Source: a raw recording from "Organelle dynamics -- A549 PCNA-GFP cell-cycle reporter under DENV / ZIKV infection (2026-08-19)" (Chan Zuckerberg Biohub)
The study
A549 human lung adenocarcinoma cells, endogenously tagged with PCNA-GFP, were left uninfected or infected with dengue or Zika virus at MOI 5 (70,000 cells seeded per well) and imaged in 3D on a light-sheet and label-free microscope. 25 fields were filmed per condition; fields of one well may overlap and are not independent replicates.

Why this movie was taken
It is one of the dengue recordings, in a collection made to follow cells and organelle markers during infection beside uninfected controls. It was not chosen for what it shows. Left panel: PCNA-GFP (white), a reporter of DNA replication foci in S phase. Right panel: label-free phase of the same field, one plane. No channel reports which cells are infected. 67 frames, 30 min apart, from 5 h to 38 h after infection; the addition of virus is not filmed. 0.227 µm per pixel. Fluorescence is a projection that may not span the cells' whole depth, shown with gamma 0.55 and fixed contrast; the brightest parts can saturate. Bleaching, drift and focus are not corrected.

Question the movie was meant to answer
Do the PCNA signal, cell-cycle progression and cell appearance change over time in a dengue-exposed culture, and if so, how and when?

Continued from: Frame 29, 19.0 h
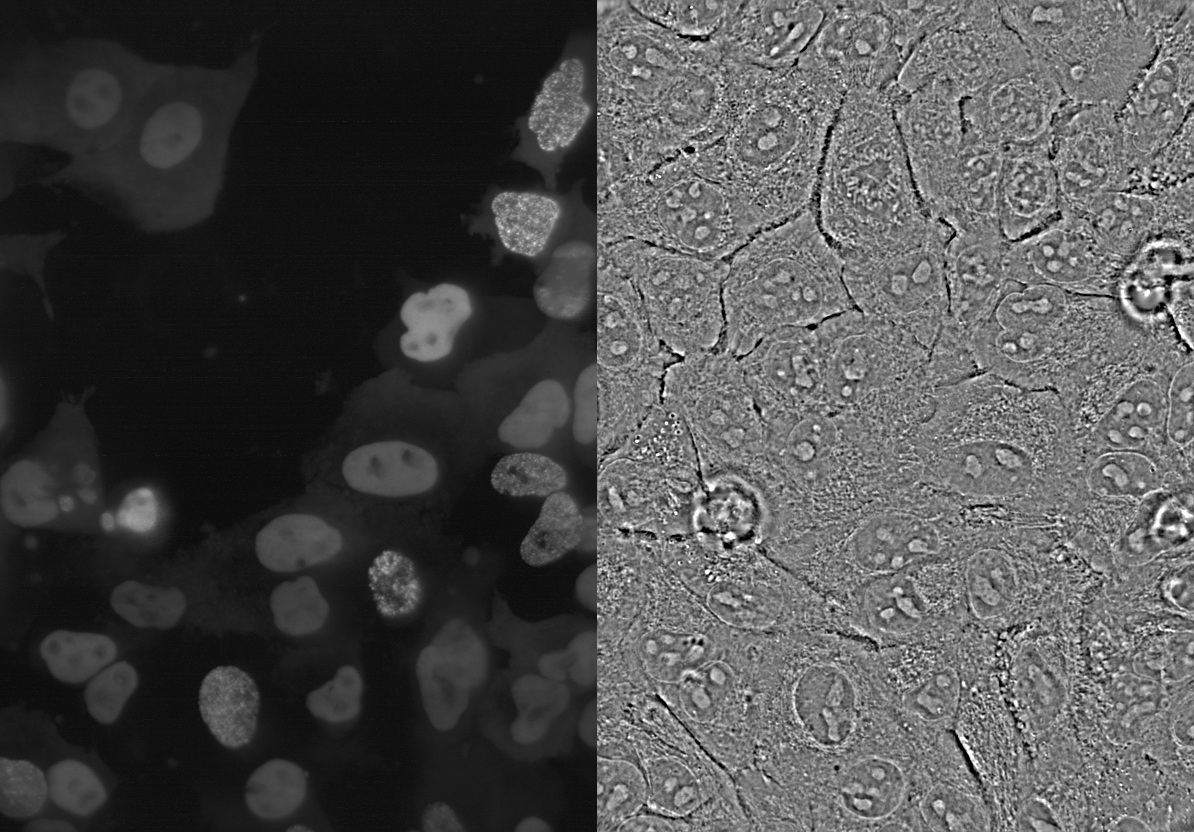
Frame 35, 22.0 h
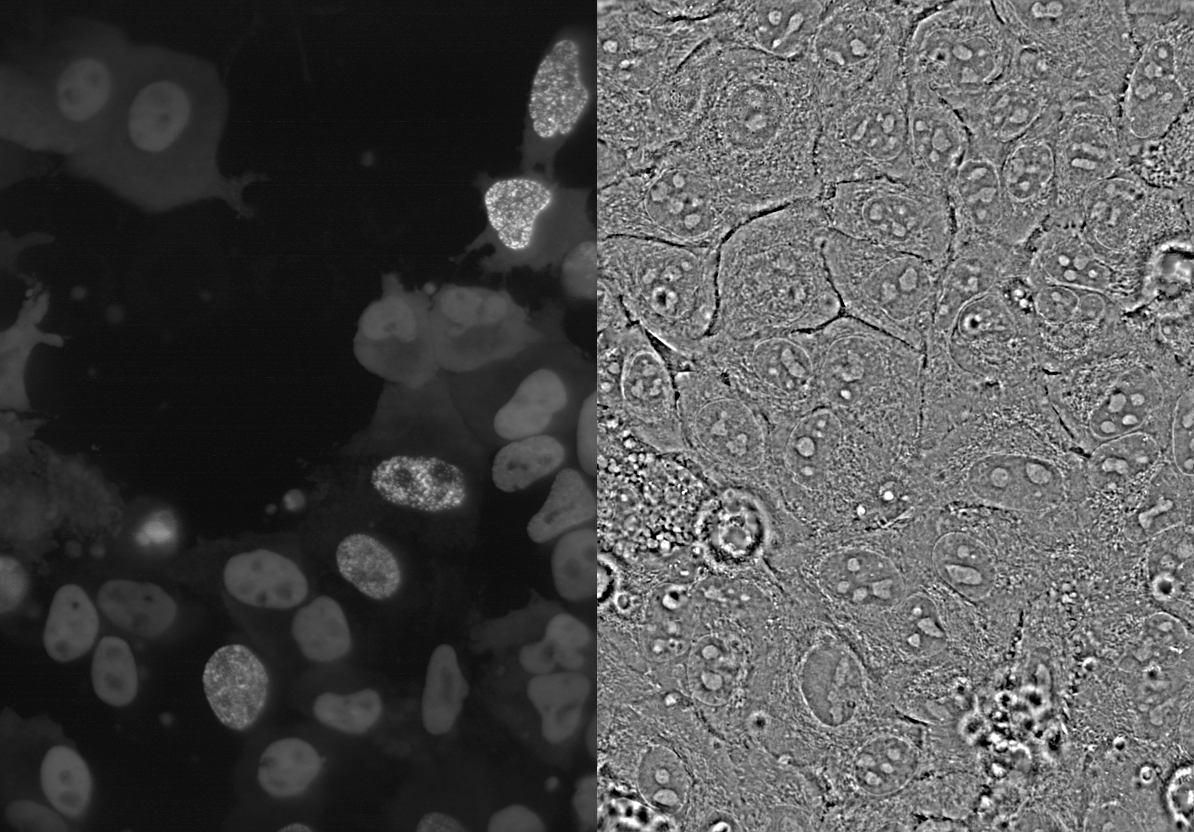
One daughter of the earliest central division now starts its own DNA replication. The upper of the two nuclei born at about 6–6.5 h has stayed smooth since, is faintly speckled at 21.5 h and is packed with bright foci by 22 h. Its G1 thus lasted about 15 h. Its sister, just below and to one side, remains smooth, so two cells with the same mother and the same exposure decide differently about entering S phase. The small replicating nucleus nearby goes from bright clumps to a fine, even pattern, as in continuing S phase.

The replicating pair at the right border lose most foci together by about 21 h, supporting shared timing. The bright lobed nucleus loses its nucleoli by 20 h, releases PCNA by 20.5 h and divides by 21 h; its daughters are rebuilding nuclear PCNA. A GFP-negative cell is in anaphase at 19.5 h.

The left cell with micronuclei rounds up and disperses PCNA by 20 h. By 21 h it is two rounded, blebbing halves, so it probably divided; these flatten into granular cells without clear nuclear PCNA by 22 h. A dim cell at the lower right blebs persistently, probably dying. Neither outcome can be assigned to virus.

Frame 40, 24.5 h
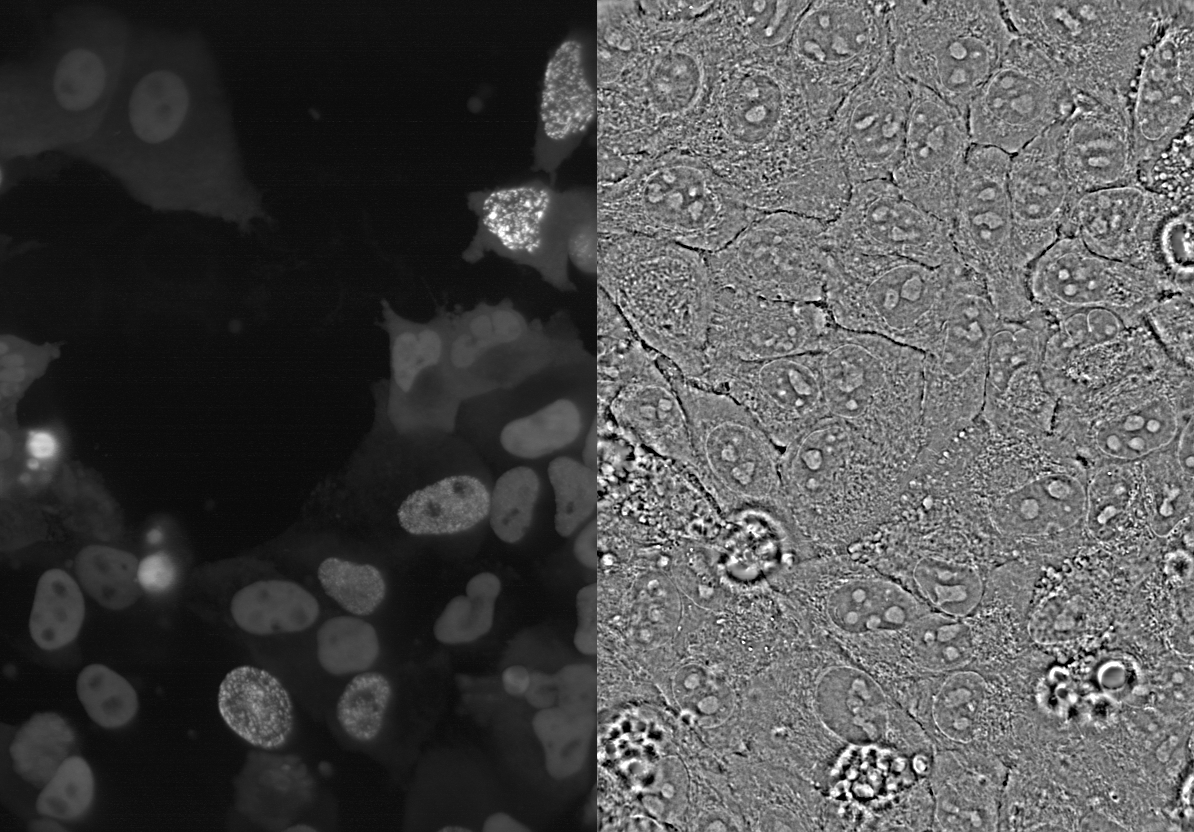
Replication, division and death continue side by side. The upper central daughter keeps PCNA foci throughout its nucleus for the whole interval, changing from bright clumps to a finer, more even pattern, as clamps spread over many forks during its first S phase. Its sister remains smooth. A smooth nucleus toward the bottom gains foci between 23 and 23.5 h, marking S-phase entry, while the replicating nucleus beside it and the bright one near the upper right border coarsen, as in mid-to-late S phase. A GFP-negative cell reaches metaphase at 22.5 h, divides by 23 h and respreads.

Another smooth nucleus near the bottom becomes dim and disperses by 24 h as its cell collapses into a grape-like cluster, resembling apoptosis that begins outside detectable S phase. The granular cells at left stay attached, with only faint nuclear PCNA 3 h after their probable division. A compact PCNA-bright body lies over them at 24.5 h but was absent 30 min earlier, so it may be a dead cell that drifted in. Near the persistent blebber, a cell is rimmed with vesicles at 23 h and its nucleus becomes constricted, possibly from stress. A viral cause remains unproven.

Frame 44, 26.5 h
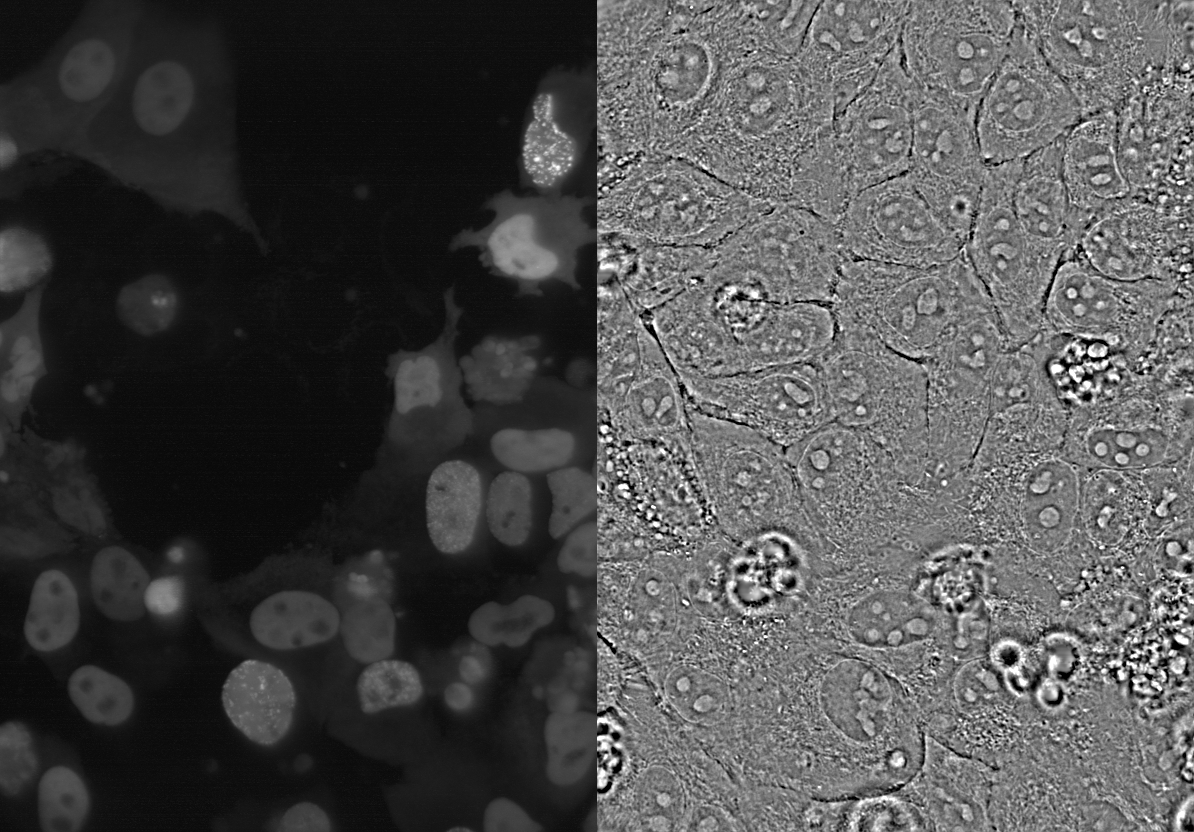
Replication runs to completion in some cells while others die from interphase. The bright nucleus near the upper right border shows a typical S-phase end: its clamps gather into fewer, larger clusters until 26 h, then unload by 26.5 h, leaving bright, smooth PCNA and dark nucleoli. It had loaded PCNA since about 10.5–11 h, so its S phase took nearly 16 h, against about 7 h reported for HeLa cells [PMC3447815]. A large nucleus near the bottom keeps only scattered points by 26.5 h, after about 12 h of replication, while the nucleus beside it keeps foci. The upper central daughter's fine foci weaken sharply by 26.5 h.

A smaller nucleus below it carries foci until 25 h, then loses its outline by 25.5 h as the cell becomes a grape-like cluster, so this cell probably died during S phase. Near the right, a cell with a lobed nucleus, probably a daughter from the 21 h division, blebs apart by 26 h; its presumed sister survives.

The PCNA-bright body over the granular left cells is gone by 25 h, so it was probably a loose dead cell. A granular cell remains attached and shows a faint PCNA-containing nucleus by about 26 h, so nuclear import is recovering slowly.

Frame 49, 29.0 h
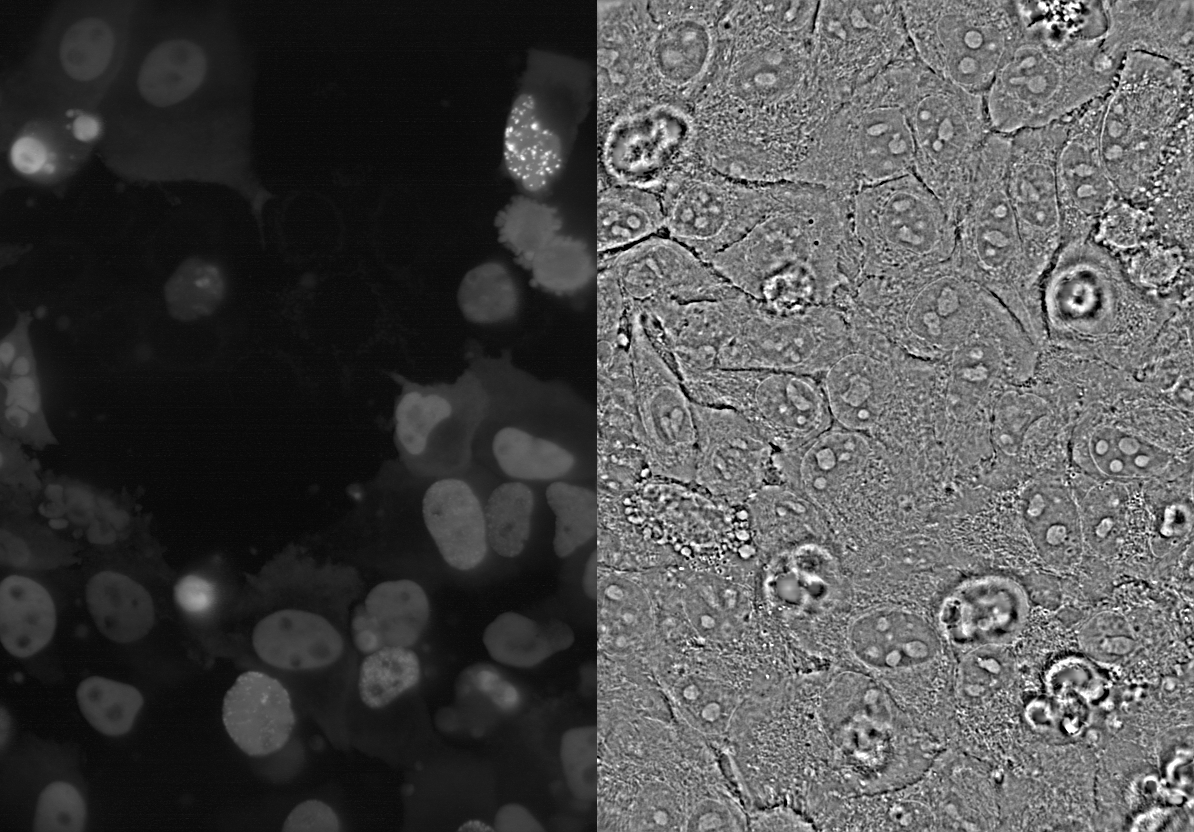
Proliferation and death continue together. The bright nucleus near the upper right border, smooth at 26.5 h, loses its envelope by 28 h, leaving a round cell filled with diffuse PCNA that has become two daughters by 28.5 h. Both are blebbing at 29 h, so its G2 lasted only about 1–1.5 h despite its very long S phase. The nucleus above it gathers its clamps into fewer, brighter clusters, as in late S phase. At left, a GFP-negative cell rounds and divides by 27.5 h, then respreads.

The upper central daughter fades from finely speckled to almost smooth by 27.5–28 h. Its strong loading lasted only about 5 h, and its foci became finer and dimmer, never gathering into the few large clusters of late S phase. It may therefore have slowed or suspended replication rather than finished it. The large nucleus toward the bottom still has points more than 2 h after most of its clamps came off, so some forks or repair sites persist.

Two grape-like dying cells become rounder, smoother-edged bodies by 28–28.5 h, probably as their blebs fuse and swell after apoptosis. One retains diffuse PCNA.

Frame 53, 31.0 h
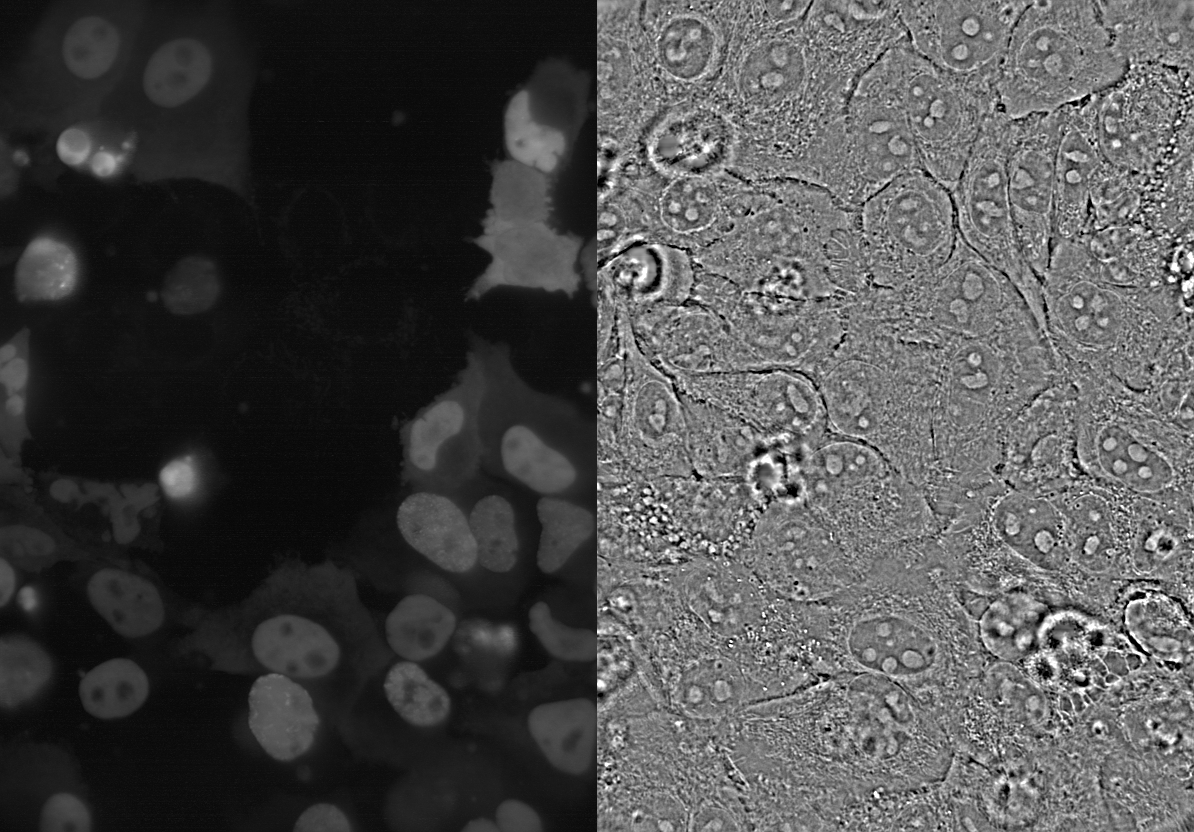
Replication still finishes while dead cells loosen from the layer. The nucleus near the upper right border completes S phase: its bright clusters thin out steadily, only a few remain at 30.5 h, and it is smooth by 31 h as the last clamps unload. It had replicated since 10 h, so S phase took about 21 h. That alone does not point to virus, because a nucleus in an uninfected field of this experiment took about 25 h. Just below, the two daughters stop blebbing and spread, yet PCNA is still diffuse through both about 2.5 h after division, so nuclear recovery is slower than in some earlier pairs. The upper central daughter, almost smooth since 28 h, becomes faintly speckled again, so a little PCNA is still or again held on its DNA.

The PCNA-bright dead body at lower left shifts by about a cell width or more, then settles beside the granular cell. Another bright round body enters from the left border. Dead cells have probably lost adhesion. The granular cell remains spread, with PCNA in several rounded compartments, probably micronuclei inherited from its micronucleated mother.

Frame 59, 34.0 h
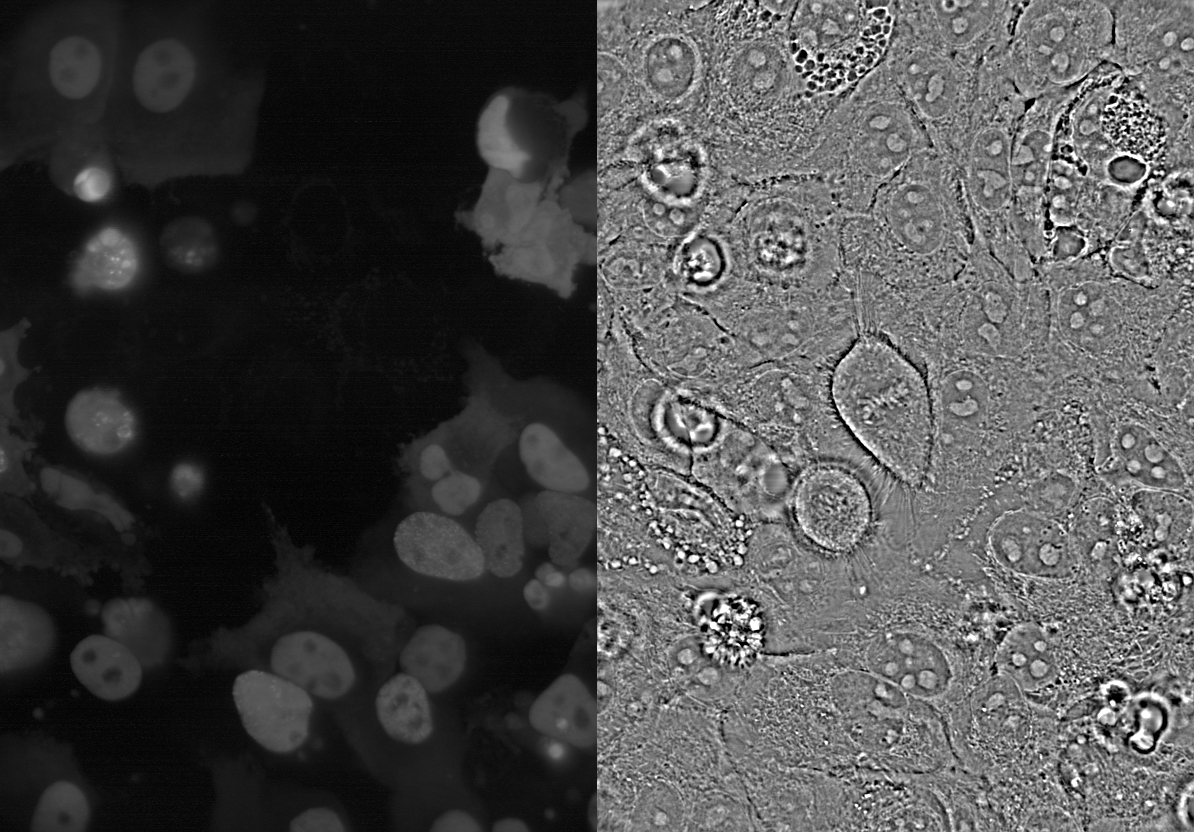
Two stresses now separate: cells still enter mitosis, while others fill with vacuoles or die. A GFP-negative cell at the top gathers clear vacuoles around its nucleus from about 32 h. The bright cell near the upper right border, smooth and so in G2 at 31 h, also has vacuoles by 32.5 h and does not enter mitosis by 34 h. Its nucleus curves around a rounded, granular, PCNA-poor region that already lay beside it before it replicated, so that region is not one of the new vacuoles. Swollen ER or endosomes could form the clear vacuoles. Zika virus causes ER-derived vacuoles in other cells [PMC7508361], but infection is not reported here.

At lower left, a smooth interphase nucleus with nucleoli gives way to a grape-like cluster by 33.5 h, resembling rapid apoptosis. A kidney-shaped nucleus right of centre pinches into two lobes without mitosis. Dead bodies appear and vanish within one frame, confirming loose drift.

Two GFP-negative neighbours retract onto fibres by 33.5–34 h, one with a metaphase plate. The large lower nucleus keeps a few fading points and has not divided more than 7 h after most of its clamps came off. The blebbing pair's PCNA stays largely diffuse, now 5.5 h after division.

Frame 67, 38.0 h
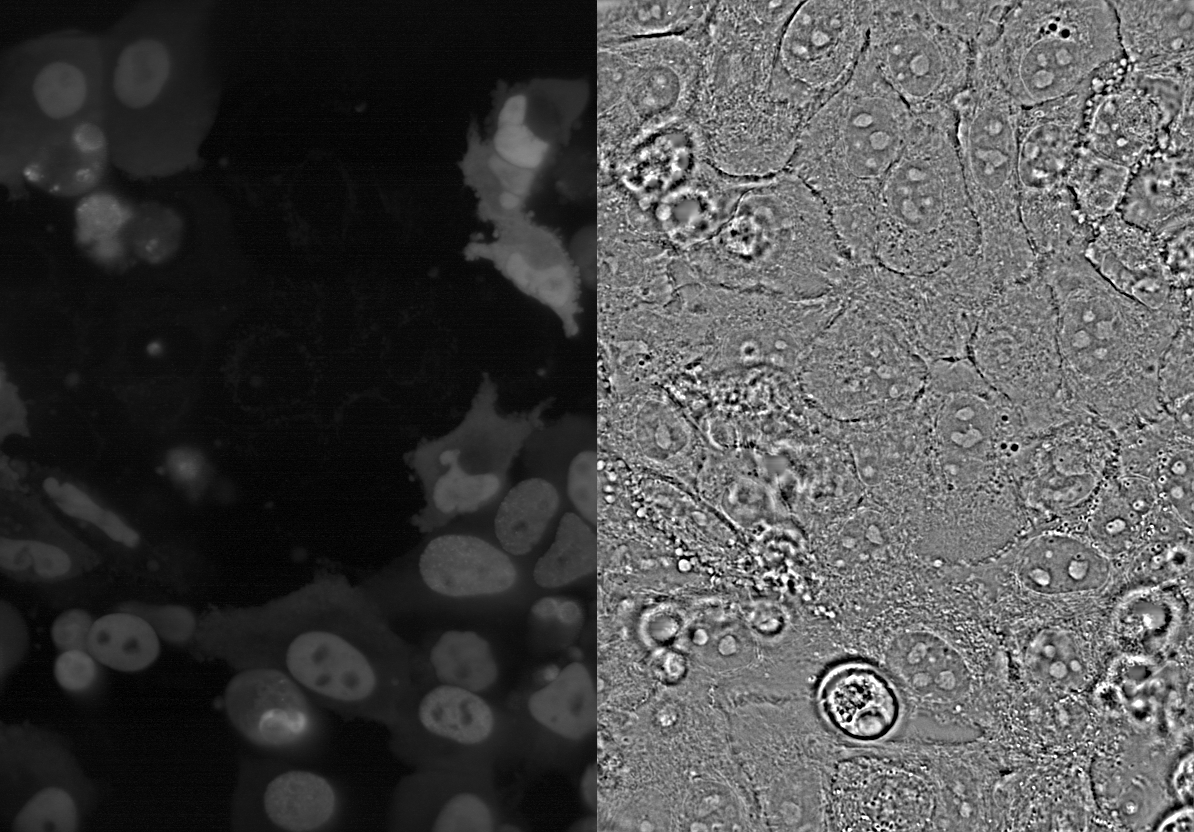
Another cell dies without dividing: the large lower nucleus still has faint PCNA grains at 35.5 h, then crumples at 36 h as its cell pulls in on fibres. The cell is a blebbing cluster by 36.5 h and a smooth, round body with rim-bright PCNA lumps by 37.5–38 h, consistent with apoptosis followed by swelling. Most of its clamps had come off by 26.5 h, so it waited about 9 h without mitosis, where other cells here left G2 within about 1–3.5 h. Unfinished replication, repair or a G2 arrest could explain this.

Both GFP-negative mitotic cells have flattened by 34.5 h, and another probable GFP-negative pair, retracted at 37.5 h, respreads by 38 h. Division therefore persists, although coarse late-S patterns are absent among labelled nuclei. The upper central daughter and the right-border pair hold only faint grain and have not divided. The pair born at 28.5 h finally shows clear PCNA-containing nuclei from about 34.5–35 h, at least 6 h after division.

The top cell's vacuoles disappear from view. The upper-right cell loses its large vacuoles by 37.5 h as PCNA shows in its shrinking outline, and the lobed nucleus right of centre becomes a crescent around a PCNA-poor mass, perhaps a vacuole or an engulfed GFP-negative cell. Without infection markers, virus cannot be assigned as the cause.

